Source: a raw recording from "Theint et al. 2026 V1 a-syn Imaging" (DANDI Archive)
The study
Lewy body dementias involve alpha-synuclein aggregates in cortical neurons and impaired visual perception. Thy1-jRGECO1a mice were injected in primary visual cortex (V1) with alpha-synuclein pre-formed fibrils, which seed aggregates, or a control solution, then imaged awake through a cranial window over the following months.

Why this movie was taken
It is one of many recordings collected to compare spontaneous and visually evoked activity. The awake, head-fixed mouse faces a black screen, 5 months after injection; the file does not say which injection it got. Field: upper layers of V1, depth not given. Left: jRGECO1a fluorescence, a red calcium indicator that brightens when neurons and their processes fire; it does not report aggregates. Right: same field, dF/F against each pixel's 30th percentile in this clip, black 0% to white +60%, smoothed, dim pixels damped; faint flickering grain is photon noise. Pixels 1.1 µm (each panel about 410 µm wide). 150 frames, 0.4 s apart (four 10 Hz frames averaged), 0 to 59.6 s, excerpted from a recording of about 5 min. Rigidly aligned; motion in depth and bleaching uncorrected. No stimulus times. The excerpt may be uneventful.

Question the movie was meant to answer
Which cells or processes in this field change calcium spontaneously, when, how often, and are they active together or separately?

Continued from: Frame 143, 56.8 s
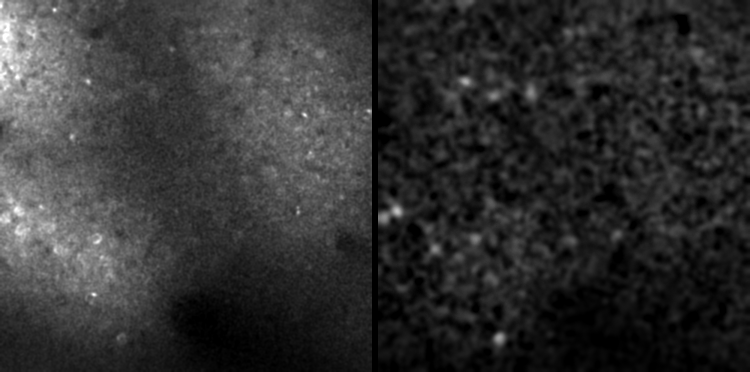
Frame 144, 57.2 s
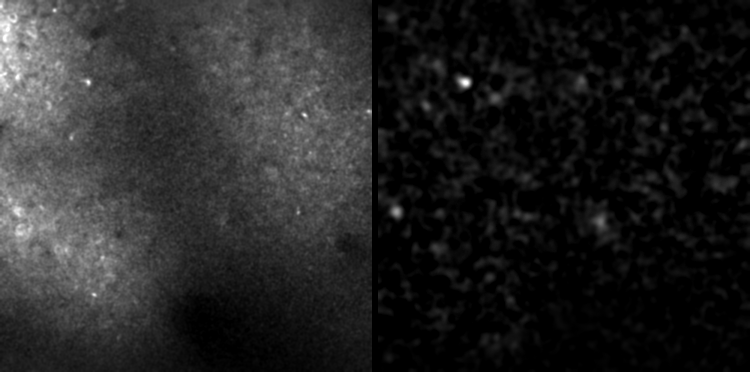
The network's recovery proves brief: neuropil falls by about 7% almost everywhere within 0.4 s, and few structures stay active. Reduced synaptic input could do this, but a depth shift probably contributes. The ring-shaped cell near the bottom vanishes along with its outline in the raw fluorescence, as does a sharp ring at lower left; losing the outline as well as the signal points to focus more than to calcium clearance alone.

Against this fall, the compact upper-left structure brightens strongly, to about its level at 56.0 s. Renewed firing is possible, but its punctum in the raw fluorescence brightens with it, which again fits indicator-rich material moving in focus rather than a firing cell.

One of the two left-edge cells persists while its neighbour fades, so they do not act as a pair. A cell beside the dim central band rises modestly as a spot about 25 µm away disappears, probably a different neuron.

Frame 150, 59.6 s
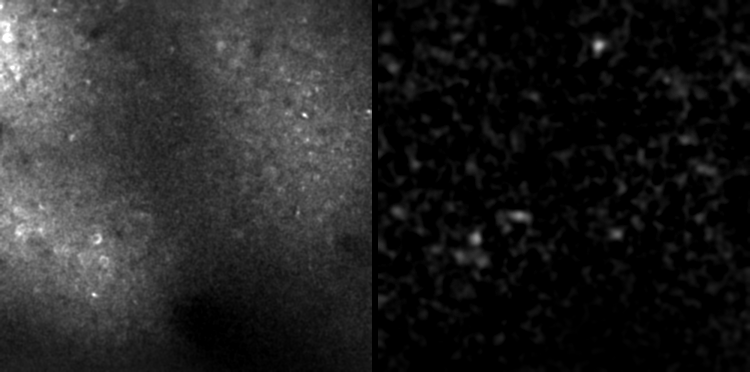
The network drops into a second lull at 58.0 s, shallower than the one at 55.2 s, then returns to sparse firing. Neuropil falls first on the right, at 57.6 s, and has largely recovered by 58.4 s; network quieting and movement in depth remain inseparable. An upper-left neuron stands out at 58.4 s, keeps about a third of its signal at 58.8 s and is gone soon after, as expected for one short burst reported by this fast indicator.

The compact upper-left structure alone stays clearly raised through the lull, then vanishes by 59.6 s as its punctum dims in the raw fluorescence. Its neighbour about 35 µm away fades with it, strengthening the focus explanation for both.

By 59.6 s a top neuron and a lower-left ring-shaped neuron are newly bright, while an elongated structure, perhaps a soma with a process, continues from 59.2 s. The ring was already visible at 58.4 s, so focus alone is less likely to explain its rise. The clip ends as it began: brief, mostly separate activity, with no convincing field-wide synchrony.

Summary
These are mainly excitatory pyramidal neurons in upper V1. Spikes let calcium into the cell, jRGECO1a brightens, and clearance then halves the signal in about 0.4 s, in line with the 0.1–0.4 s reported for this indicator in V1 [PMC6181368, PMC4846379]. With only a black screen, recurrent, thalamic and arousal-related inputs probably set who fires.

Throughout the minute, a few scattered neurons fired briefly and handed activity to others. A clean single transient peaked at 19.6 s. Two distant cells coincided at 22.0 s, then fired out of step at 27.2–28.8 s. One upper-left ring-shaped neuron fired at 30.4, 32.4 and 34.8–35.2 s, an upper-right one at 35.6 and again at 36.4 s, and three left-hand cells peaked together at 49.6 s.

Twice, at 11.6 and 51.2 s, the brain shifted in depth just as many cells appeared, and the tissue took several seconds to settle back. Diffuse fluorescence rose for about 0.8 s both times. It dipped near 24.8, 54.8–55.2 and 58.0 s. These field-wide changes are less secure than single-cell transients seen against steady or falling neuropil. Fluorescence also declined by about 5% over the minute, which favours apparent lulls late in the clip.

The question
Partly answered. Individual cell bodies, and sometimes neuropil, change calcium spontaneously, mostly separately: typically about half a dozen spots stand out at once, with shifting membership. Most transients last about 0.8–2 s. Some cells recur: one upper-left neuron stands out at the same place on at least seven occasions, including 11.6, 20.0, 22.0, 27.6, 30.8, 45.2 and 50.4 s.

The frames at 0.0, 22.0, 35.2 and 59.6 s show the sparse pattern, and 51.2 s shows the broadest apparent co-activation. The number of cells active together exceeded what random shifts of their timing produce only at 51.2–51.6 s; elsewhere clustering was only slightly above chance. The 51.2 s event cannot be accepted as synchrony, because the focal plane changed with it. The same caution applies to the five cells at 11.6 s. Event rates remain uncertain because cells leave focus and shadows hide some. The clip cannot say whether alpha-synuclein altered anything, since the injection is unknown and there is no comparison.

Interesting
1. Recurring neurons change partners. The upper-left cell fired near an upper-right cell at 22.0 s, but out of step with it at 27.2–28.8 s and with other cells at 30.8 and 50.4 s. Loose shared drive or chance could explain this. Confidence is high for recurrence and low for the cause. Test by tracking cells over the full recording and comparing their overlaps with time-shuffled data.

2. The broadest events may accompany body movement. Depth steps at 11.6 and 51.2 s each came with a diffuse rise that ended after about 0.8 s while the tissue stayed displaced, so the rise may include real activity. Axial shifts of several micrometres are known in awake mice [PMC7318612], and some V1 excitatory cells respond to running in darkness [PMC5030095]. Confidence is high for the steps, low for their cause and for the activity. Test with pupil and movement recording, multi-plane imaging and a calcium-independent second fluorophore.

3. A compact upper-left structure stayed bright at 14–18.8 s, returned at 46.0–46.8 s and persisted through the 55.2 and 58.0 s lulls, and it matches an intensely bright punctum. It may be lysosomal indicator, known for jRGECO1a [PMC4846379], moving through focus rather than firing. Confidence is moderate for the focus effect and low for lysosomes at this site. Test with a z-stack, then LAMP1 and phospho-synuclein staining of the same site.

